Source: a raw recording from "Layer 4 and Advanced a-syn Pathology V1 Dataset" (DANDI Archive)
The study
The authors inject alpha-synuclein preformed fibrils, which seed Lewy-like aggregates, into mouse primary visual cortex (V1) and image neuronal calcium there in vivo, in layer 4 at 3-6 months after injection and in other mice at an advanced stage of pathology.

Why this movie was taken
It is one of many recordings made to follow V1 activity; it was not picked for what it shows and may be uneventful. A live Scnn1a-Cre:GCaMP8s mouse is imaged by two-photon microscopy 6 months after injection; whether it got fibrils or was a control is not stated. GCaMP8s, mainly in layer 4 excitatory neurons, brightens when they fire; it does not label aggregates. The run is labelled DG, read as drifting gratings; stimulus times are not stored. Left: fluorescence. Right: the same field as dF/F against each pixel's 30th percentile in this clip, 0% (black) to +66% (white); fine speckle is noise, embossed edges are tissue motion. Raw frames 595-1194 of 1500 (10 per s) are averaged in fours: 150 frames, 0.4 s apart, 0 to 59.6 s on the clip clock. Averaging blurs fast events. Frames are rigidly aligned and smoothed; contrast is fixed; no bleaching correction. Scale unknown; view may be rotated or mirrored.

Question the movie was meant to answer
Which cells in this V1 field change in calcium signal during the visual stimulation run, when, and how are the changes distributed in space and time?

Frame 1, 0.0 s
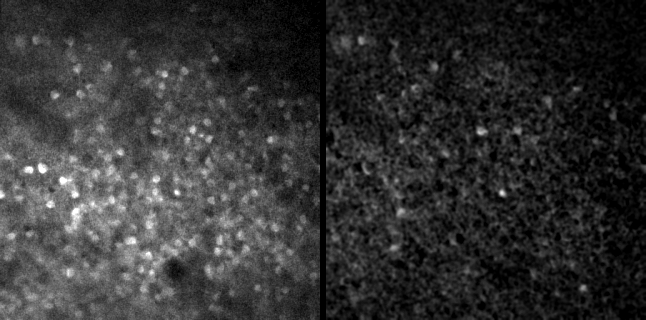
This field holds a population of V1 neurons, mainly layer 4 excitatory cells, whose somata are packed amid a diffuse glow of labelled dendrites and axons. Layer 4 is the main target of visual thalamic input. When these cells fire, calcium enters through voltage-gated channels and binds GCaMP8s, which brightens within tens of milliseconds and fades more slowly. In healthy mouse V1, a drifting grating drives only the cells tuned to its orientation, direction and position, so sparse, changing subsets are expected. The run can show which cells fire and whether they do so together. It cannot show alpha-synuclein aggregates, nor tell us whether this animal received fibrils.

At this moment few somata are strongly active, but the network is not at rest. Only about a dozen scattered cells stand clearly above their own baseline, the strongest a compact cell near the middle of the field, while the glow of dendrites and axons is already about 8% above baseline. Several of the brightest somata show little dF/F, so their brightness probably reflects indicator level or steady calcium rather than a current transient. The thin crescent beside one bright soma is more likely a motion edge than activity. The round dark gap among the lower cells is probably a blood vessel. Whether a grating is on is unknown.

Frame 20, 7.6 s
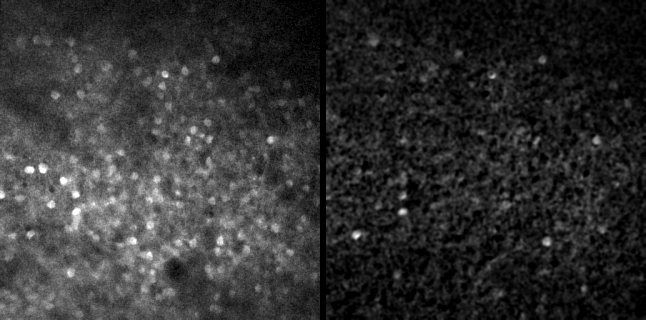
The active subset turns over within seconds, as expected when different layer 4 cells receive enough drive to fire at different times. The mid-field cell bright at the start is quiet by 1.2 s, when two neighbours in the upper left and a cell to the right of centre light up. By 4.0 s two lower cells, far apart, are strong. The one right of the vessel peaks at 4.4 s, falls by 6.0 s and recovers at 6.4 and 7.6 s, so it probably fired in repeated bouts. In the bright left-hand cluster one soma is active for most of the interval, with peaks at 2.0 and 6.0–6.8 s, while another, bright at rest, flares only at 5.2–6.0 s. By 7.6 s a new cell near the left edge leads.

The diffuse glow between somata swings faster than that turnover: it dips at 0.8, 2.8 and 4.4–4.8 s and rises by about 8–13% at 2.0, 3.6–4.0, 5.2 and 7.6 s, evenly across the field. Shared input to dendrites and axons is plausible, and in mouse V1 neuropil is known to respond strongly to gratings (PMC5519560). Out-of-focus light carries the same swing into the vessel, so its darkness cannot confirm this; arousal, a grating or axial motion could each contribute.

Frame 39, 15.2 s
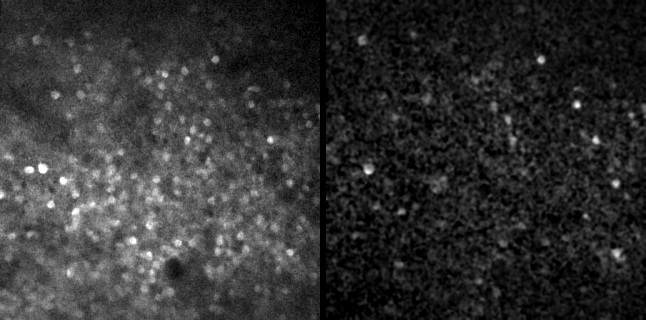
The network swings between field-wide lows and shared rises, while individual cells follow their own timing. At 8.8 s the diffuse glow is at its lowest yet, by 11.6 s it peaks about 17% above baseline across the field, and by 12.4 s it is back at baseline; a second rise crests at 14.4 s, most strongly toward the right side. Tissue displacement is clear at 11.6–12.4 s, but the climb begins at 10.4 s, before it, so synchronous input to dendrites and axons probably starts the rise. Counting the earlier rises at 5.2 and 7.6 s, the crests come at uneven intervals of about 2–4 s, so no stimulus rhythm is established yet.

A mid-field cell rises at 11.2 s, peaks at 12.0–12.8 s and fades slowly to 15.2 s, outlasting the glow, so its firing is not just the shared signal. An upper-right cell flares at 11.2 s, dims, then brightens again at 14.0 s and stays up, suggesting renewed firing. A far upper-left cell is strong from 12.0 to 13.2 s. In the bright left-hand cluster, one soma peaks at 12.8 s and another is up from 13.2 to 15.2 s, so high resting brightness does not mean these cells are silent. Several right-side cells become active together, most strongly at 14.4–14.8 s.

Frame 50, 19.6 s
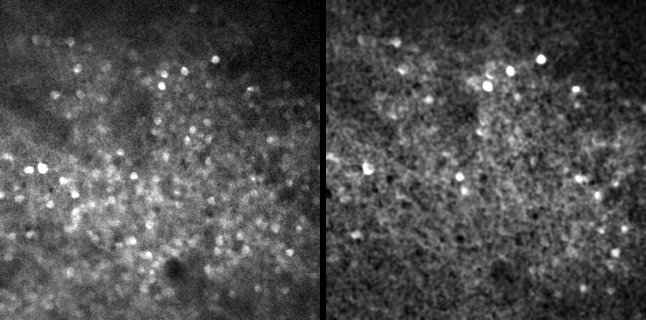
The population drops into a deep shared low at 16.8 s, then re-engages in two steps, ending with more strongly active somata than at any earlier point. At the low the labelled dendrites and axons and nearly all somata sit at or below baseline. The diffuse signal first rises about 12% at 18.0 s, dips at 18.4 s, and then climbs to about 23% at 19.6 s, the largest rise so far.

A cell left of centre lights up sharply with the first rise at 18.0 s and stays elevated to 19.6 s, while an upper-left cell and one at the left edge are also active around 18.4 s. The upper-right cell leads the second rise from 18.8 s. Several right-side cells are up by 19.2 s, and two more upper cells and a left-hand cluster soma are strong by 19.6 s. A shared drive may therefore be recruiting a subset in a staggered order rather than all at once.

Dark soma-sized spots stand out at 19.6 s, but these somata are themselves about 10% above baseline and the tissue keeps its alignment, so they are more likely less active cells set against a bright glow than displaced ones. The lows at 8.8, 12.4 and 16.8 s are about 4 s apart. Repeated gratings could pace the network this way, but so could arousal or periodic movement.

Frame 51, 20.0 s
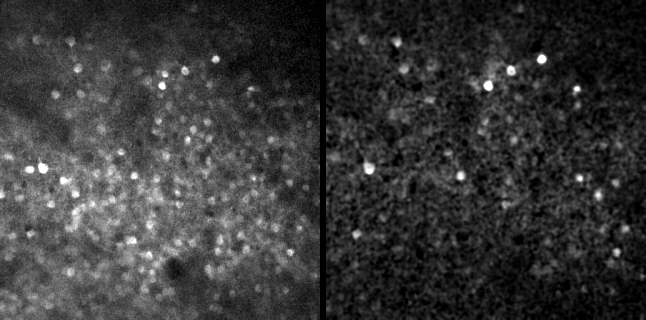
The shared signal falls by about half within 0.4 s while a scattered set of somata stays active, so these cells' calcium is separable from the diffuse glow. Three upper cells, the left-hand cluster soma, the cell left of centre and several right-side cells remain well above baseline; the third upper cell and the left-of-centre cell are still gaining. Continued firing or calcium not yet cleared from the last spikes could each hold them up, and one interval cannot separate these.

The glow of dendrites and axons falls across nearly the whole field at once. A drop in shared synaptic drive could do this, because GCaMP8s can decay on this time scale (about 0.2 s for half-decay in fly neurons, PMC10060165). The dark soma-sized spots fade as the glow around them does, and the somata hold their positions and sharpness, so displacement is not needed to explain the change. The close neighbour of the left-of-centre cell flared for this single interval only and is already near baseline, which fits a brief burst or a momentary focus change.

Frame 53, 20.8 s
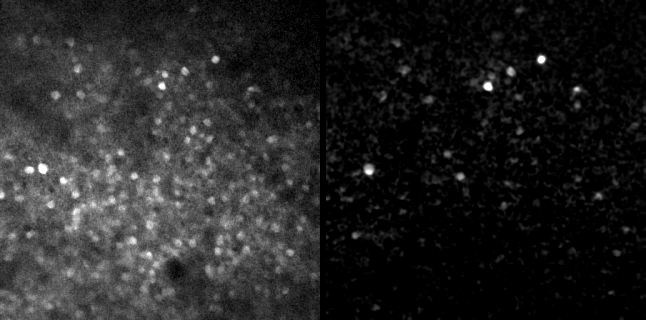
The network settles into another shared low, and the cells active at 20.0 s drop out at different rates. The left-of-centre cell and the right-side cells dim step by step over 0.8 s, and the third upper cell falls more slowly. This graded fading suggests that firing has slowed or stopped and calcium is being cleared while GCaMP8s unbinds it. Two upper cells and the left-hand cluster soma stay strongly elevated, so they probably fired more or kept firing. The upper pair sits at the display ceiling, which could hide some decay.

The glow of dendrites and axons also keeps falling, to baseline or below across most of the field. Somata hold their positions without new crescent edges, so this looks like waning activity, though slow axial drift remains possible. This low comes 4 s after the one at 16.8 s, continuing the spacing of the earlier lows and strengthening the case for a pacing of about 4 s.

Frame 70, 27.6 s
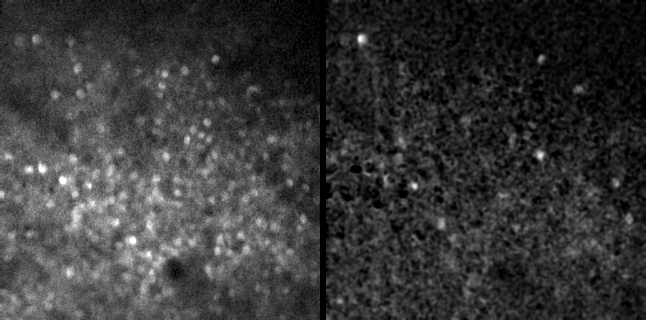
The active ensemble turns over again, with cells staying elevated for very different times. One upper cell stays at the display ceiling to 24.8 s and then fades gradually, which suggests repeated firing followed by calcium clearance. Its upper partner declines in steps from about 22.8 s and is weak by 25.2 s. The left-hand cluster soma dims at 23.2–23.6 s, recovers at 24.0–25.2 s, then fades.

Two upper-left cells flare at 24.4–24.8 s, just as the diffuse glow sinks to its lowest point yet, so they probably fired without a field-wide drive. One is nearly gone by 26.4 s while the other is fading. A right-of-centre cell rises at 25.6–26.0 s and stays up; one in the left half follows at 26.4 s and fluctuates.

The shared signal rises at 22.8–24.0 s, strongest toward the right side, collapses at 24.8 s, rises weakly at 25.6 s and returns more strongly at 27.6 s. The 24.8 s low again comes 4 s after the last one, so the slow pacing persists with smaller swings inside it. Some dark soma-sized spots around the left-hand cluster at 27.6 s are below their own baseline, which points to displacement, so the far upper-left cell's new brightness could be firing or a shift into the focal plane.

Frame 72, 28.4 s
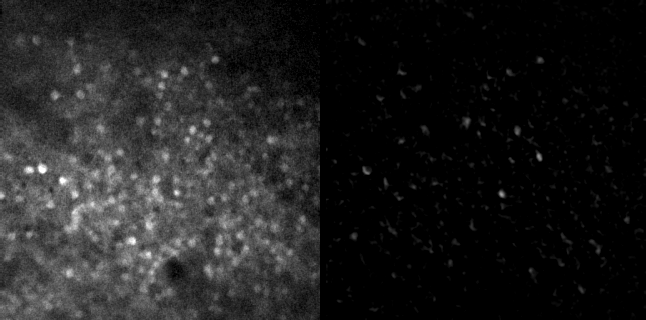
The shared signal falls over 0.8 s to one of the deepest lows so far, and most of the active ensemble disappears with it. Dendrites, axons and nearly all somata sit at or below baseline by 28.4 s. Less firing and rapid GCaMP8s decay could contribute, but many somata now show only thin crescents or partial rims, across the whole field. That pattern fits a change in tissue position better than calcium changing within whole cells, so this low cannot be taken as a measure of network silence.

The far upper-left cell loses most of its signal by 28.0 s and keeps only a faint edge, so a shift into focus now looks the likelier cause of its earlier flare. The right-of-centre cell dims more gradually, consistent with calcium clearance. A mid-field cell instead brightens at 28.0 s as the glow falls and remains compact at 28.4 s, making it the best candidate for new firing, though improved focus could also contribute.

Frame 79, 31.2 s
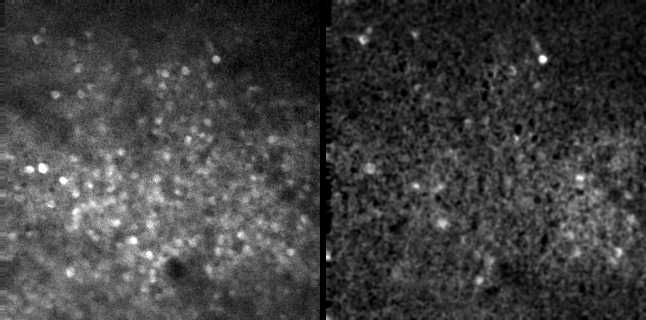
Individual cells fire in sequence during the shared low, before a field-wide rise returns. An upper mid-field cell strengthens at 28.8 s, peaks near 29.2 s and fades over about 2 s. An upper-left cell appears at 29.2 s, stays strong to 30.4 s and is nearly gone by 31.2 s. Both are compact somata that rise while the surrounding dendrites and axons stay low, so local firing followed by calcium clearance is likely. A cell left of centre builds up to 30.8 s, and the left-hand cluster soma is up at 30.4 s.

The diffuse signal returns by 30.4 s and climbs to 31.2 s, most strongly on the lower right, while an upper-right cell flares. Regional input could contribute, but paired bright and dark spots and a larger alignment shift show that tissue displacement does too.

The mid-field cell I favoured as newly firing at 28.4 s vanishes by 28.8 s, so a focus change is now at least as plausible.

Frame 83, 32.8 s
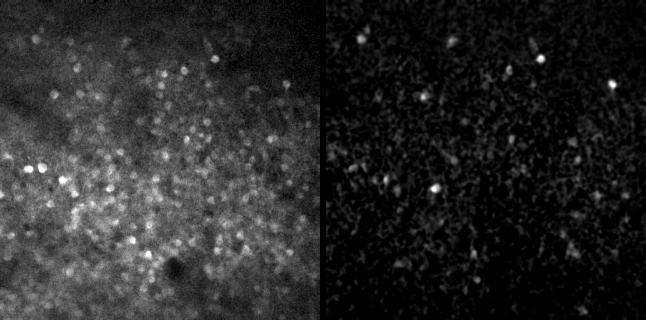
The shared rise crests at 31.6 s and then collapses, while individual cells follow their own timing. Labelled dendrites and axons brighten widely, most on the lower right, dim by 32.0 s and drop to or below baseline by 32.8 s. Embossed texture at 32.0–32.4 s and sharper somata afterwards suggest that tissue settling back into position contributed to that last fall.

The far upper-left cell stays bright from 31.6 to 32.4 s as the glow declines, then fades, so it probably fired; my focus explanation for its earlier flare is now less secure. The upper-right cell remains strong throughout, along with a thin process beside it, possibly its dendrite sharing the calcium rise. One left-hand cluster soma builds from 32.0 s, peaks at 32.4 s and has lost about half its signal 0.4 s later, while the tissue is still moving, so firing and displacement cannot be separated.

A left-of-centre cell and a far upper-right cell appear by 32.4 s and strengthen as the glow falls. Both are compact, so new firing is likely, though improved focus could help.

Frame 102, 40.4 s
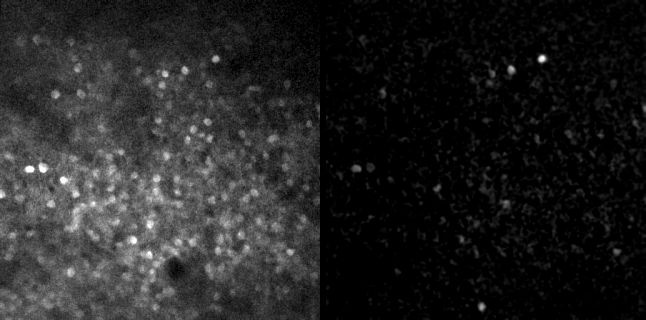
A few cells fire persistently while most of the population passes through shared lows at 34.4, 36.8 and 40.0–40.4 s, with rises of similar size between them, cresting at 35.6 and 38.4–38.8 s. The lows at 36.8 and 40.4 s again sit close to the 4 s spacing, while the one at 34.4 s comes late. The left-of-centre cell fades by 34.0 s and the far upper-right cell dims, as expected when firing stops and calcium clears. The upper-right cell dims at 36.8 s, then returns to the display ceiling by 38.4–40.0 s, so it probably fired again. The thin process beside it fades by 34.0 s while the soma stays bright, so my suggestion of a shared dendritic calcium rise is now less secure.

An upper neighbour switches on abruptly at 35.6 s, stays strong through the low at 36.8 s, then fades slowly with partial renewals. One of the two very bright left-hand cluster somata also rises at 35.2 s and stays up, fluctuating, to 39.6 s, so it is not silent. At 38.0 s the dendrites and axons brighten, most toward the lower right and then more evenly by 38.8 s, while a bottom cell and a right-edge cell flare; a lower-right cell peaks at 38.8 s. Somata show little embossing and keep their alignment, making this a better candidate for regional synaptic input than earlier rises. By 40.4 s the glow has collapsed and these recruits are dimming.

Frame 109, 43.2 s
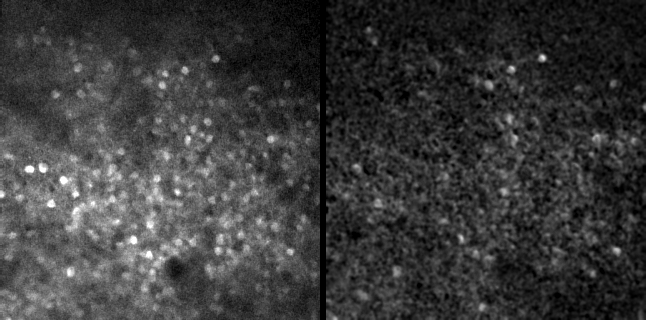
The network comes out of another shared low into a broad, stepwise rise. Dendrites, axons and nearly all somata are at or below baseline at 40.8 s, 4 s after the low at 36.8 s. A weak lower brightening at 41.2 s mostly fades by 41.6 s, then the diffuse signal climbs from 42.0 s and covers most of the field by 43.2 s, about 13% above baseline. Shared synaptic input could drive this. Streaky texture at 42.4 s shows brief displacement, but the structure is steady again by 42.8–43.2 s while the glow keeps climbing, so movement is unlikely to explain the whole rise.

The upper-right cell falls from the display ceiling after 40.0 s but stays elevated to 43.2 s, as if firing slowed without stopping. Its upper neighbour and the bottom cell dim overall as calcium clears. A third upper cell is up modestly from 42.4 s, while a right-side cell brightens as a compact soma only at 43.2 s; both probably fired. A soma left of the vessel flares at 42.0–42.4 s as an elongated streak, so motion is at least as likely there. One left-hand cluster soma regains only a partial rim, weak evidence for renewed firing.

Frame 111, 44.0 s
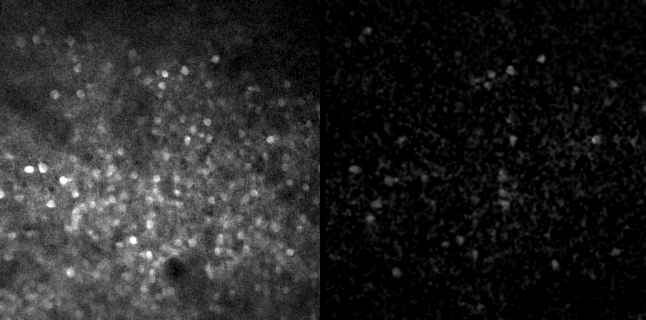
The broad rise ends within 0.8 s, leaving a scattered set of somata modestly above baseline. The glow of dendrites and axons falls unevenly: by 43.6 s it has dropped on the left and along the bottom but lingers right of centre, and by 44.0 s it is near or below baseline almost everywhere. Waning regional input and GCaMP8s decay could produce this sequence, and the somata keep their positions and sharpness throughout, so displacement is not needed to explain it. The dark spot beside the left-hand cluster at 43.6 s is hardly below baseline and may simply be an inactive soma.

The upper-right cell holds to 43.6 s, then dims clearly, consistent with slower firing and calcium clearance. Its upper neighbour and a right-side cell peak at 43.6 s, as the glow is already falling, so their calcium is probably their own; the third upper cell fades to about half. A lower-left cell stays compact. The left-hand cluster soma changes from a partial rim to a fuller, dim body; weak firing or refocusing could explain that. The soma left of the vessel nearly vanishes at 43.6 s and only faintly returns at 44.0 s, too weak a change to interpret.

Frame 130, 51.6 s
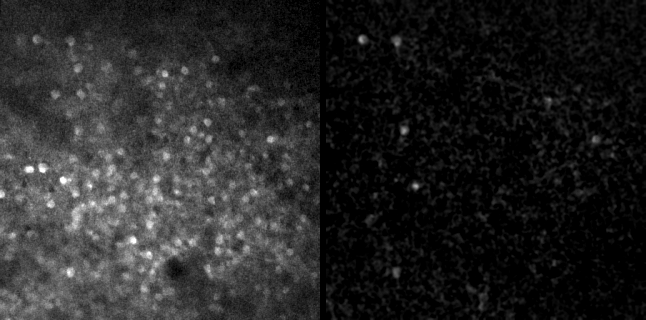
The shared signal sinks to a deep low at 45.6 s and stays subdued, with weak rises of only a few percent at 47.6–48.4 and 50.4–51.2 s and another low at 48.8–49.2 s, while a few cells keep their own timing. The two lows remain close to the 4 s spacing, but the swings are now small. Most of the scattered somata from 44.0 s are gone by 45.2 s, when one left-hand cluster soma is fading from a brief flare at 44.8 s. A cell just right of that cluster is strong at 46.0–46.8 s, down at 48.0 s, then back from 49.2 to 51.6 s, peaking near 50.8 s. A cell above it follows a similar late course from 48.8 s. Both stand out while the dendrites and axons around them are at a low, so separate bouts of firing are likely; similar tuning could explain their overlap.

At 48.0 s several somata rise amid a faint diffuse brightening that is slightly stronger on the right and lower parts of the field and clears by 49.2 s. At about 2–3% it is too weak to read as regional input.

The far upper-left cell is strong from 47.6 to 49.2 s, faint at 50.4 s and up again at 51.6 s with a new neighbour. The tissue is steady and the glow near baseline at 51.6 s, so this last rise is more likely firing than a focus shift.

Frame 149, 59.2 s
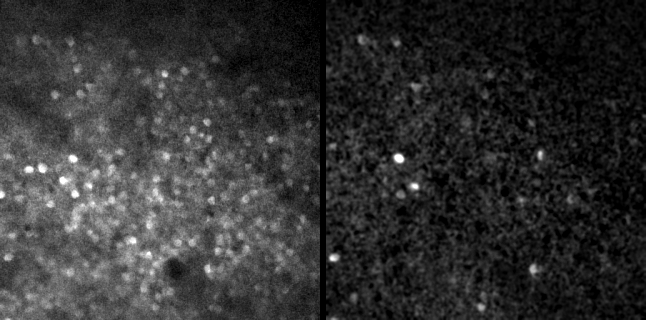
The active ensemble shifts to a new leader through a deep shared low. A left-hand cluster cell is briefly up at 54.8 s, returns at 56.4 s, is clear at 56.8 s and doubles to the display ceiling at 57.6 s, where it stays to 59.2 s, becoming one of the brightest somata in the fluorescence. Because it rises as the dendrites and axons reach their low at 56.8 s, it probably fires repeatedly from its own drive. Its neighbour just right of the cluster peaks at 53.2 s, again at 54.8 s, drops near baseline at 55.6 s and strengthens from 58.0 s. The cell above that one peaks at 52.8–53.2 s, is near baseline by 55.2 s, returns sharply at 56.4 s and is gone by 59.2 s, consistent with two bouts of firing. Upper-left and right-of-centre cells are also strong around 52.4–54.8 s.

A lower cell flares at 56.8 s and then fades as calcium clears. The diffuse glow makes a brief rise at 56.0 s, drops to the 56.8 s low, which again fits the 4 s spacing, and climbs through 58.8 s. During this last rise a cell right of the vessel and a left-edge cell come up. The tissue keeps its alignment, so shared input is a better explanation for the climb than displacement, although a few dark somata beside the leading cell leave some doubt. The far upper-left pair, absent from 53.6 to 58.0 s, reappears faintly at 59.2 s; weak firing or a small focus shift could explain it.

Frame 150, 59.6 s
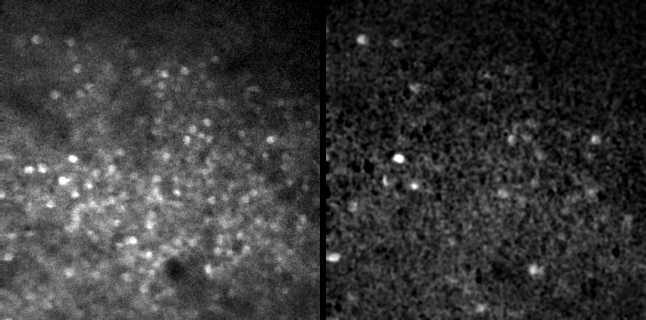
The shared signal rises again as the clip ends, while the persistently active cells hold their own levels. Dendrites and axons brighten across the middle and lower parts of the field, so shared input may contribute. However, a dark soma-sized spot beside the left-hand cluster, a partial rim on one of its somata, dimming of several bright somata and a new shift in the field show that the tissue is also moving.

The leading cluster cell stays at the display ceiling, and the left-edge cell and the cell right of the vessel remain elevated, so continued firing is likely. The neighbour just right of the cluster dims slightly. A compact right-of-centre cell loses about half its signal within 0.4 s as two others, above the centre and toward the right edge, come up; with displacement, this swap is not secure evidence of turnover. One far upper-left cell brightens while its partner fades, so a shared focus shift alone does not explain that pair well.

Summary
Layer 4 excitatory cells relay thalamic visual input. When they fire, calcium enters and GCaMP8s brightens, then dims as calcium is cleared. Here sparse, scattered somata took turns: roughly 50 had at least one clear transient, usually about 5–20 at a time. About a dozen were active at 0.0 s, and a different set stood out at 20.0 s, when three upper cells and a left-hand cluster soma stayed bright as the shared glow collapsed. The upper-right cell was strong again from 31.2 to about 40 s, dimmer at 43.2 s, and quiet at 59.6 s. By then a cluster cell that had been inconspicuous at rest led the field.

Labelled dendrites and axons also rose and fell together, by up to about 23%, with a clear period of 4.0 s. Lows at 0.8, 4.8, 8.8, 12.4, 16.8, 20.8, 24.8, 28.8, 36.8, 40.8, 49.2 and 56.8 s fall within about 0.4 s of that spacing; the cycle near 33 s ran late and the swings weakened after 44 s. More somata were active when the glow was high. Two other recordings of this mouse show the same period; of three other mice, one shows it weakly and two do not. A clock-like period suggests repeating gratings, although stimulus times are missing. Tissue displacement is clear around 12, 28–32, and 59.6 s, but overall the glow does not track it, so movement cannot explain the rhythm. Compact cells with gradual fades, or rises against a falling glow, are the most secure evidence of firing.

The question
The movie answers it partly. It shows which cells change and when: the three upper cells and left-hand cluster soma at 20.0 s, the upper-right cell from 31.2 to 43.2 s, and a cluster cell, a left-edge cell and a cell right of the vessel at 59.6 s. Active somata are scattered, and nearby cells are no more correlated than distant ones; no travelling wave was evident. The diffuse signal is mostly field-wide but sometimes favours the right side, as at 14.4, 22.8 and 31.2–31.6 s. Many single cells outlast or ignore the 4 s cycle. Brief changes during the displaced periods remain uncertain. Without stimulus times, no response can be tied to a grating or orientation, and neither fibril treatment nor pathology can be inferred.

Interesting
1. The shared signal of dendrites and axons repeats every 4.0 s, in both halves of the clip, well beyond what slow random fluctuation would give. In mouse V1, neuropil responds to gratings strongly and more reliably than neighbouring somata (PMC5519560), so this may be the stimulus cycle. Confidence in the period is high, in its cause moderate; a periodic instrument or body rhythm is possible. Test by aligning the full 1500 frames to stimulus, running and pupil records.

2. The upper-right cell and its upper neighbour share episodes near 19–24 and 35.6–44 s, more than shifted traces would predict, while a third upper cell joins strongly only in the first. They could share tuning or input. Confidence is moderate for the pair and low for the trio. Test with orientation tuning and trial-by-trial correlations over the whole run.

3. The two brightest left-hand somata look steady but are not silent: one is elevated on and off from about 13 to 27 s, the other from 35.2 to 39.6 s. High indicator expression or raised resting calcium could make their relative changes small. The events are fairly secure; the cause of the brightness is not. Test with lifetime imaging of a suitable calcium sensor, repeat sessions, and post-hoc phospho-alpha-synuclein staining matched to the same cells.

